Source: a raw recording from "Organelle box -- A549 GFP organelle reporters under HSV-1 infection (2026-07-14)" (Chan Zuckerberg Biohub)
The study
A collection of live A549 human lung adenocarcinoma cells, each well carrying one GFP-tagged organelle marker, left uninfected or given mCherry-tagged herpes simplex virus 1 (HSV-1) at MOI 3. It lets each marker be followed with and without virus. For this marker there are 32 infected fields (wells C4, D4) and 18 uninfected fields (A4, B4).

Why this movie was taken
It is one infected field of many, not chosen for what it shows, and may be uneventful. Four panels show the same field: top left, GFP-tagged MAP1LC3B, a marker for autophagosomes (maximum projection, which may not span the whole cell depth); top right, label-free phase, one plane; bottom left, the virus's mCherry, which fills infected cells, one plane; bottom right, Hoechst (DNA), one plane. Spinning-disk confocal, 0.351 µm per pixel. Only 6 frames, at 0, 3, 6, 9, 12 and 15 h after virus was added; cells can move, divide or detach unseen between frames. Fluorescence is reduced in size, with gamma 0.7 and fixed contrast; the brightest parts can saturate. Bleaching, drift and focus are uncorrected.

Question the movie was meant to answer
Do the GFP-MAP1LC3B signal, cell shape, nuclei and viral mCherry change over 15 h after virus addition, and if so when and in which cells?

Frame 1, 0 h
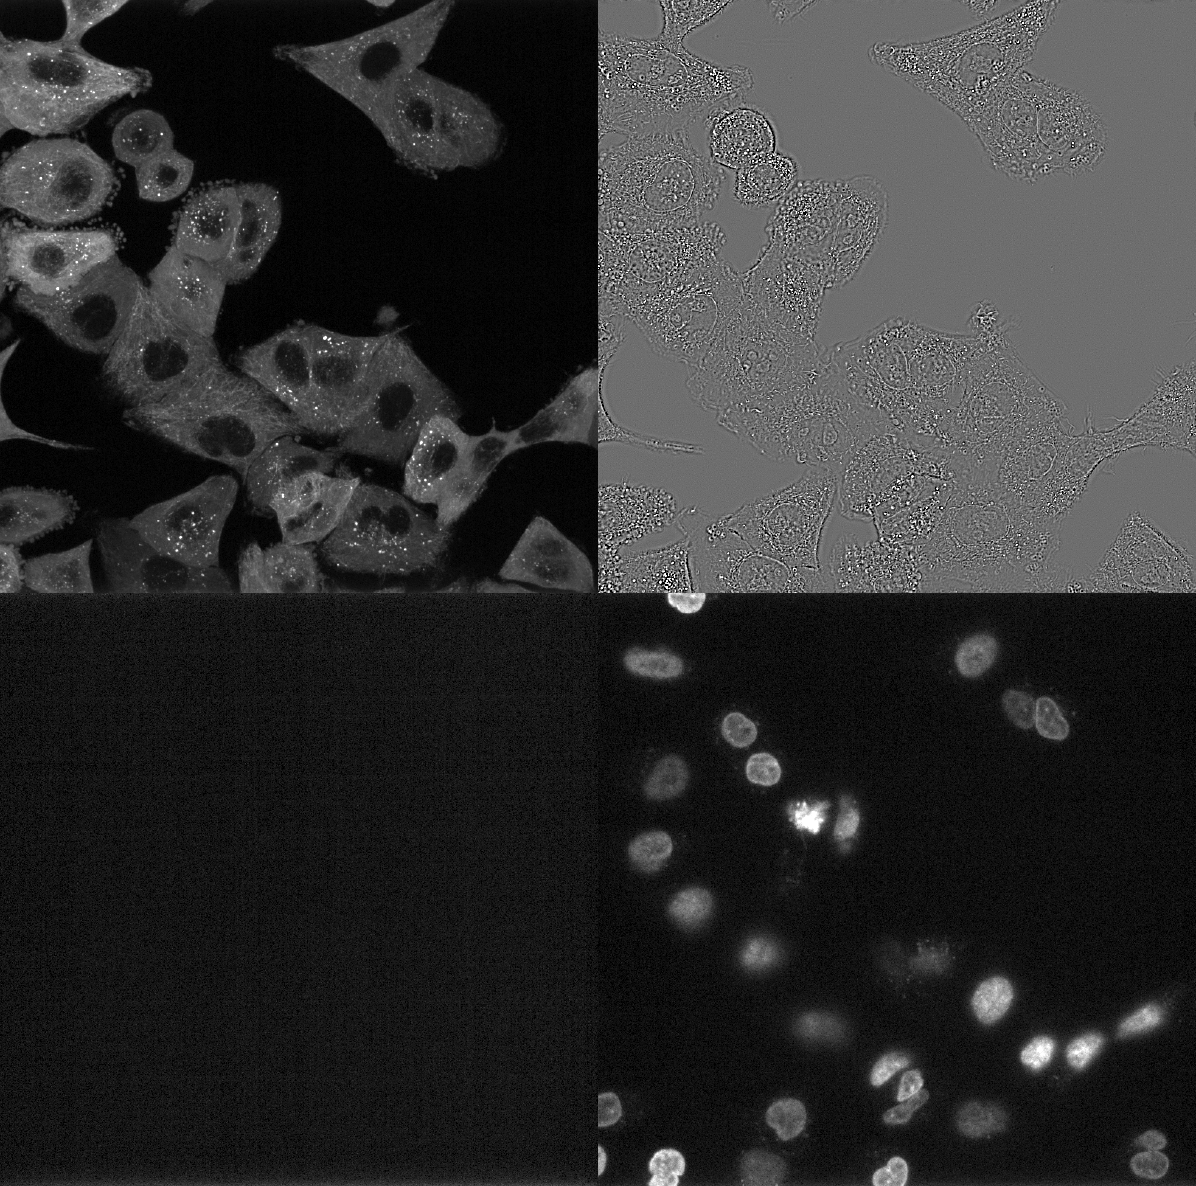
These A549 lung carcinoma cells carry a reporter for autophagy, the pathway that wraps cytoplasm in double membranes and sends it to lysosomes. Unlipidated LC3B is soluble in the cytosol; once coupled to phosphatidylethanolamine, it sits on autophagosome membranes and appears as puncta. Puncta number reflects the balance between formation and lysosomal clearance, so more puncta need not mean more flux. HSV-1 challenges this balance: in other work, infection triggers stress signalling that can induce autophagy, while viral ICP34.5 restrains it through Beclin 1 and Us11 through PKR.

At 0 h the virus has only just been added, and no cell shows mCherry above background, as expected before viral gene expression. The cells are mostly spread and in contact, with a gap of bare substrate. They already have basal autophagy that differs from cell to cell: some hold many bright LC3B puncta, often near the nucleus, while others are mostly diffuse. Faint fibres in several flat central cells may be LC3B along microtubules, which it is known to bind. Most nuclei are smooth ovals that exclude much of the GFP. One has ragged, condensed chromatin, perhaps entering mitosis, though dying is possible. Two adjoining round cells with intact nuclei are probably recent daughters.

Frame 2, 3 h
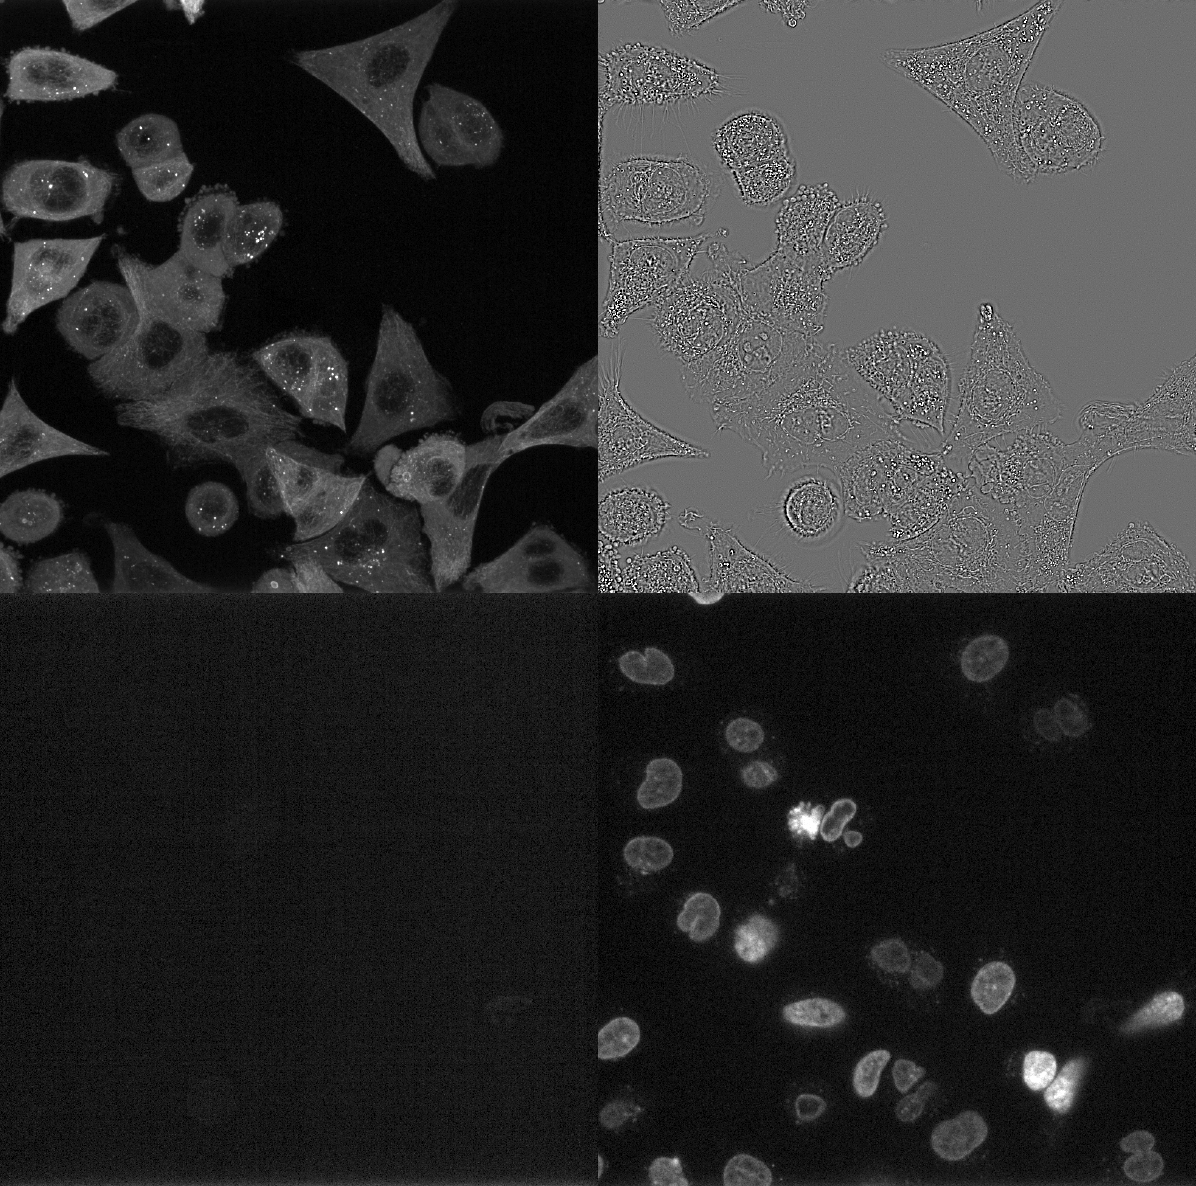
The cells are retracting before most show any viral reporter. Contacts have opened, edges have pulled in and left thin retraction fibres, and cell-covered area has dropped from about 50% to 45%. It also drops in two other infected fields, whereas cells in three uninfected fields spread further, so this goes with virus addition rather than ordinary motility. A spread, puncta-rich lower cell has probably rounded up, since a round cell with an intact nucleus now sits there.

mCherry is just above background in that round cell, in the right-hand cell of the upper pair and in a thin body at right. The nuclei of those two cells already have Hoechst thinned in the centre (centre about 0.4 of the rim, against 0.6–0.9 in other intact nuclei sampled). This fits early viral replication compartments, which in Vero cells coalesce at about 4 h and push host chromatin outward as they expand (PMC6832731), though focal plane could contribute.

Many cells hold fewer bright LC3B puncta and a dimmer diffuse pool, while the right-hand cell of the upper pair and a two-nucleus cell near the centre keep bright clusters. Puncta density also falls in two of three uninfected fields, so the dip does not require virus; recovery from handling, bleaching or changed turnover could explain it. A few ring-shaped LC3B structures may be enlarged autolysosomes or LC3-coated vacuoles.

The ragged chromatin persists unchanged after 3 h, making normal mitotic entry unlikely; arrest or death fits better.

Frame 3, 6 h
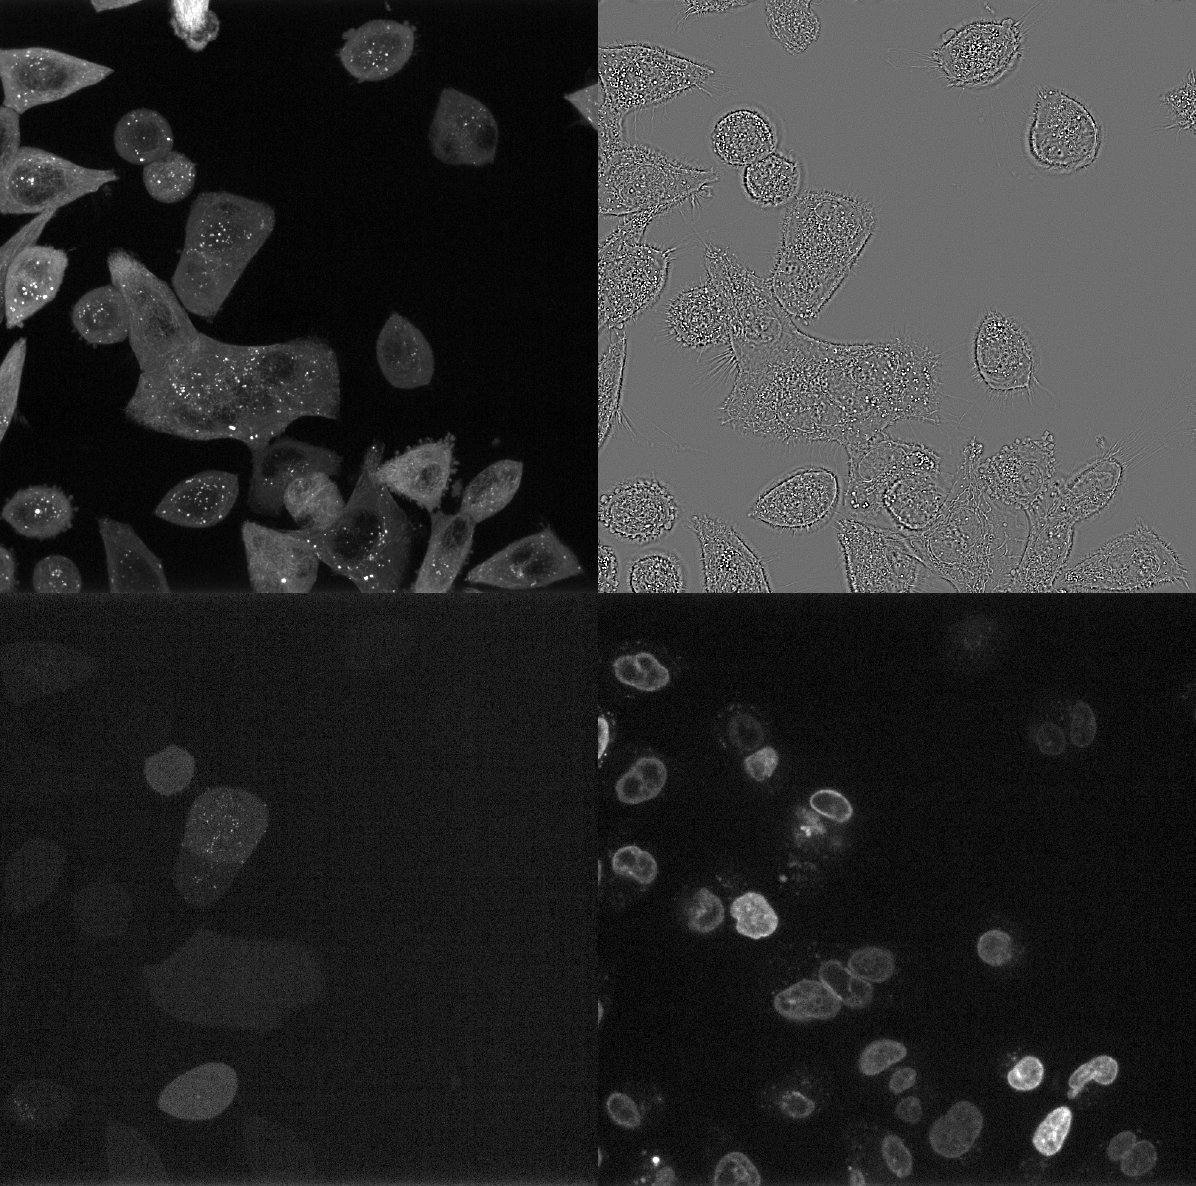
Viral gene expression is now unmistakable in a subset of cells: mCherry is clearest in a lens-shaped lower cell, the lower of two round cells, and the upper group, and weaker in the large central patch. Most others are faint or negative, so infection is starting unevenly. The lens-shaped cell is probably the faint round cell of 3 h. Its partial respreading argues that rounding there was not lasting cytopathic damage.

Bright LC3B puncta have rebounded, more than doubling across the central patch, and are plentiful in the lens-shaped cell. The rebound exceeds anything in three uninfected fields, so infection probably contributes, though one other infected field lacks it. An upper cell with only a trace of mCherry also has many; because the reporter lags entry, that cell need not be uninfected. Formation and slowed clearance remain indistinguishable.

Cells are also beginning to merge. The flat central cell and two-nucleus neighbour now form one continuous area with three nuclei and even mCherry, possibly virus-driven fusion. In the upper group, the border between the ragged-chromatin cell and its right-hand neighbour has disappeared: one evenly mCherry-positive cell now holds an oval nucleus and the dimmer, dispersed ragged DNA, while an mCherry step still marks off the third cell below. Tight overlap could look similar. Two triangular cells have contracted into ovals with little or no mCherry, so retraction does not simply track reporter expression.

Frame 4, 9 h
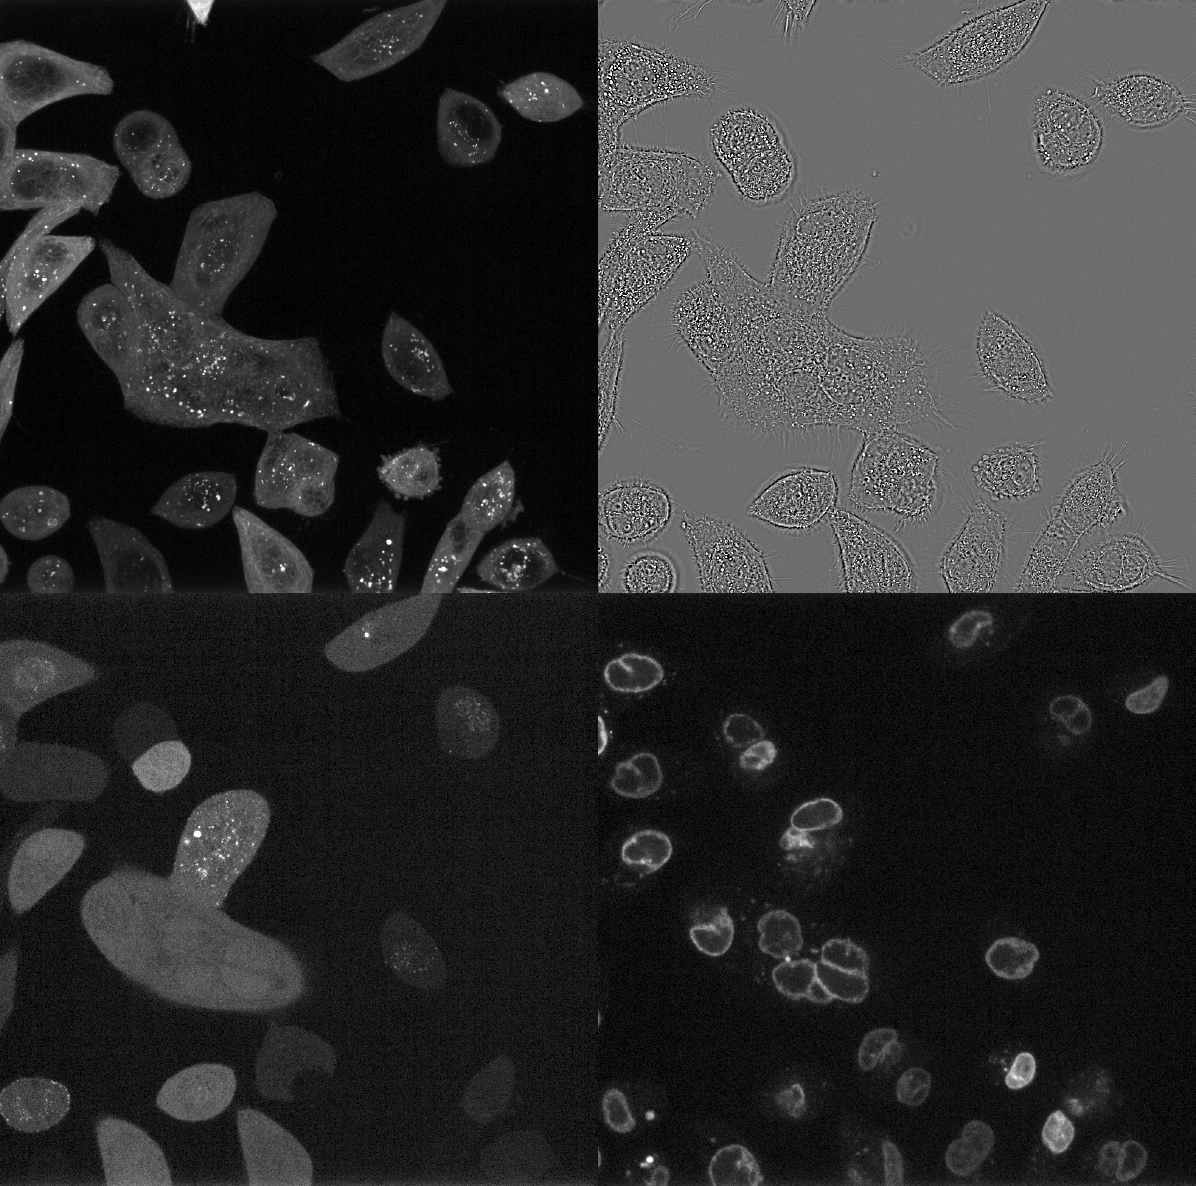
HSV-1 expression has spread to most cells, and some infected cells are very probably fusing. The elongated cell beside the central patch had no mCherry at 6 h but now matches the patch, and its once-bright nucleus has dimmed to join four or more similar clustered nuclei, as expected if cytoplasms mixed. The round neighbour has nearly the same mCherry, but an outline still separates it in LC3B and phase, so its fusion is uncertain. In the upper group the mCherry step seen at 6 h has evened out, which also fits mixing. The two round cells press together but keep a sharp mCherry difference, so contact alone is not enough. In other work, viral glycoproteins drive such fusion.

Hoechst is now rim-weighted in many more nuclei, including that of the elongated cell, consistent with viral replication compartments displacing host chromatin (PMC5378911). The fainter round cell has the more hollow nucleus of its pair, so reporter brightness is a poor measure of how far infection has advanced.

LC3B puncta remain abundant in the central mass, but are also prominent in lower-right cells with little mCherry, while a bright lower-left cell has few. Autophagosome load therefore does not track reporter level. A nearby spiky cell has rounded further and is still blebbing without clear mCherry, so its stress may not require strong viral expression.

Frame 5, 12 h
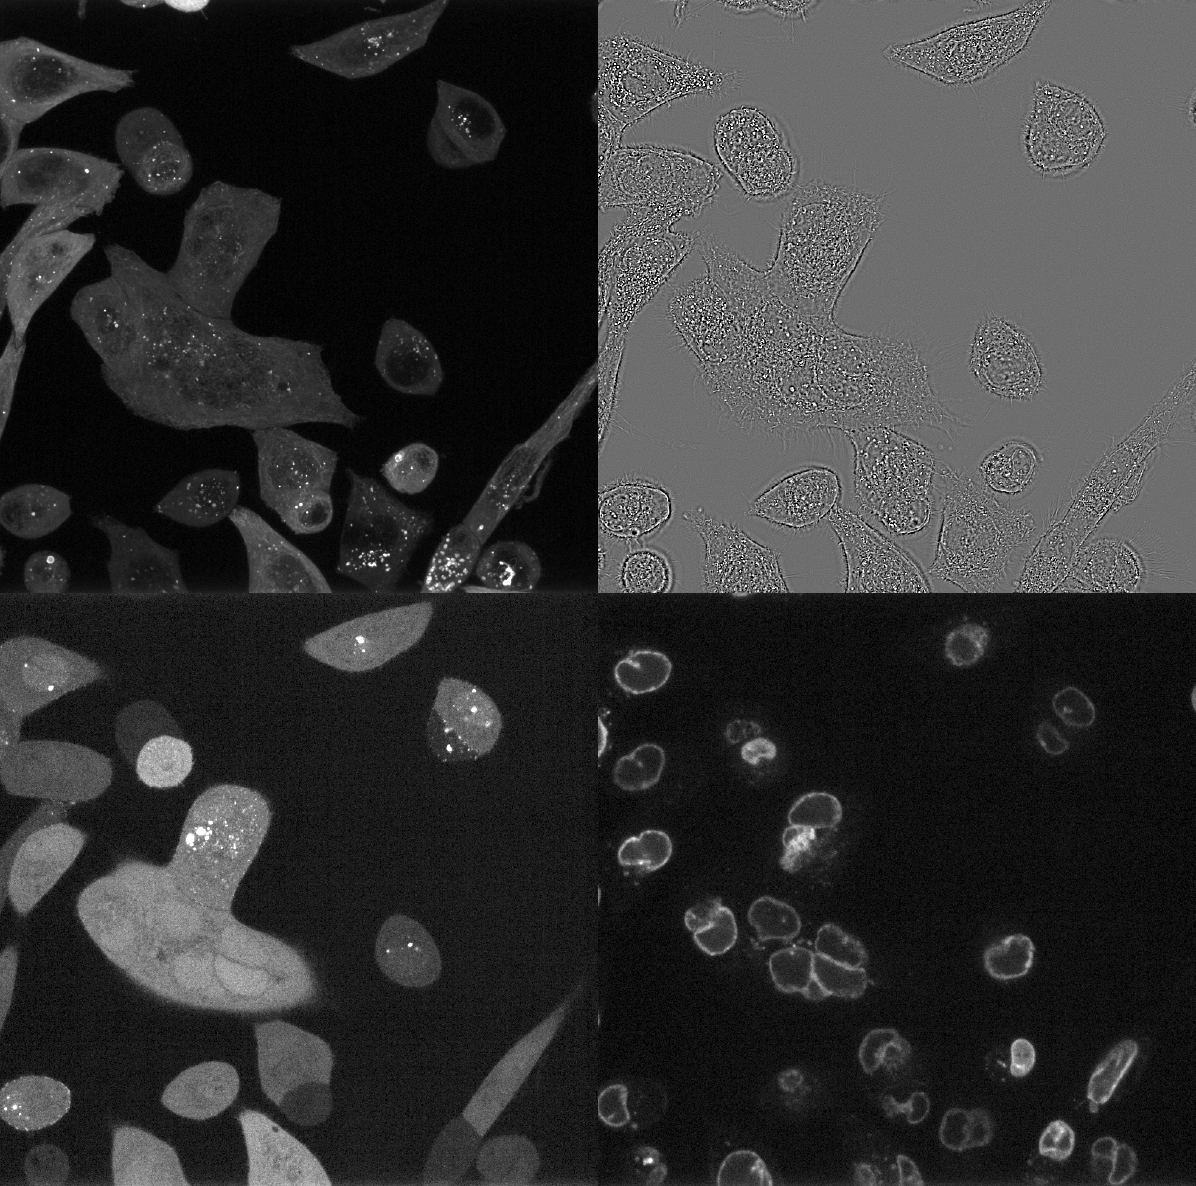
HSV-1 expression has intensified in most infected cells, and previously faint cells now express it too, so infection is still advancing asynchronously. In the central mass, mCherry is brighter over several clustered nuclei, whose rim-weighted Hoechst still fits viral replication compartments. The cell pressing on its upper side stays separate: a boundary lies between them, and mCherry brightness and foci differ across it. That upper cell gathers its largest mCherry foci beside the ragged DNA, now compact again. In the upper right, what passed for one cell is plainly two, with two hollow nuclei and a sharp mCherry step between them.

LC3B puncta in the central mass have fallen by more than half and also thinned in left-hand cells, whereas the richest loads sit in lower-right cells with little or no mCherry. Viral restraint of autophagosome formation could explain this, as could faster clearance. Less reporter production under host shutoff may contribute, but the mass's diffuse LC3B fell much less than its puncta, so dimming alone is unlikely.

Fine mCherry specks have given way to fewer, larger foci in two right-hand cells. Acid-stable mCherry in lysosomes is possible, but protein aggregates are too. The blebbed cell is now smooth and round, still mCherry-negative, with a compact bright nucleus and a large LC3B-bright body.

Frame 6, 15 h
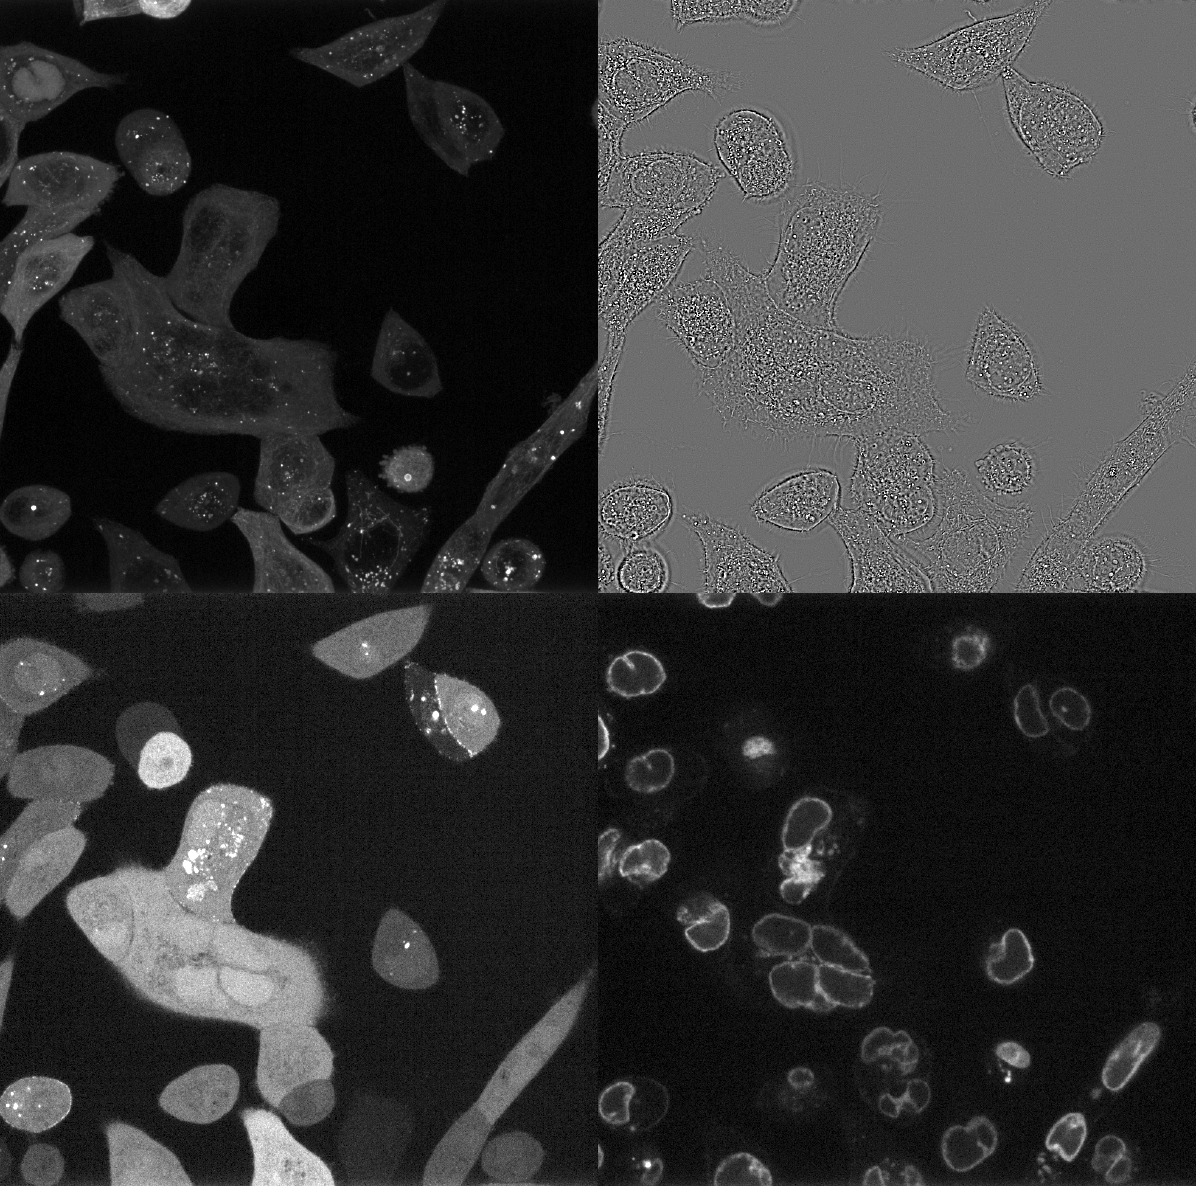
HSV-1 expression is still rising at 15 h without widespread detachment: mCherry has strengthened in the central mass, the cell beneath it and the lower-right elongated cells. The central mass still holds a tight nuclear cluster with marginal Hoechst, supporting fusion there, while a curved boundary encloses its left lobe more sharply than before, favouring a separate cell.

In the upper-right pair, mCherry foci now form a beaded line along the shared border, where only a few sat at 12 h, and others stud the margin of the central mass's upper neighbour. Lysosomes alone explain this poorly; virions or viral membrane proteins gathering at contacts are possible, since HSV-1 is known to spread across junctions, but whether this mCherry marks particles is unknown.

The LC3B-rich lower-right cell now has faint mCherry. Its cluster of bright puncta persists, and LC3B also lies along new thin, branching strands around the nucleus. These may be tubules drawn from autolysosomes, as in lysosome reformation elsewhere, but LC3B on other filaments is possible.

The upper-left infected cell has shifted diffuse LC3B into its nucleus: the nuclear-to-cytoplasmic ratio has risen from about 0.35 to 2, with nuclear signal up and cytoplasmic signal down. A leaky envelope alone would only even out the two pools, so nuclear retention or altered transport is more likely. The mCherry-negative round cell is blebbing again around a smaller nucleus with nearby Hoechst fragments, probably dying.

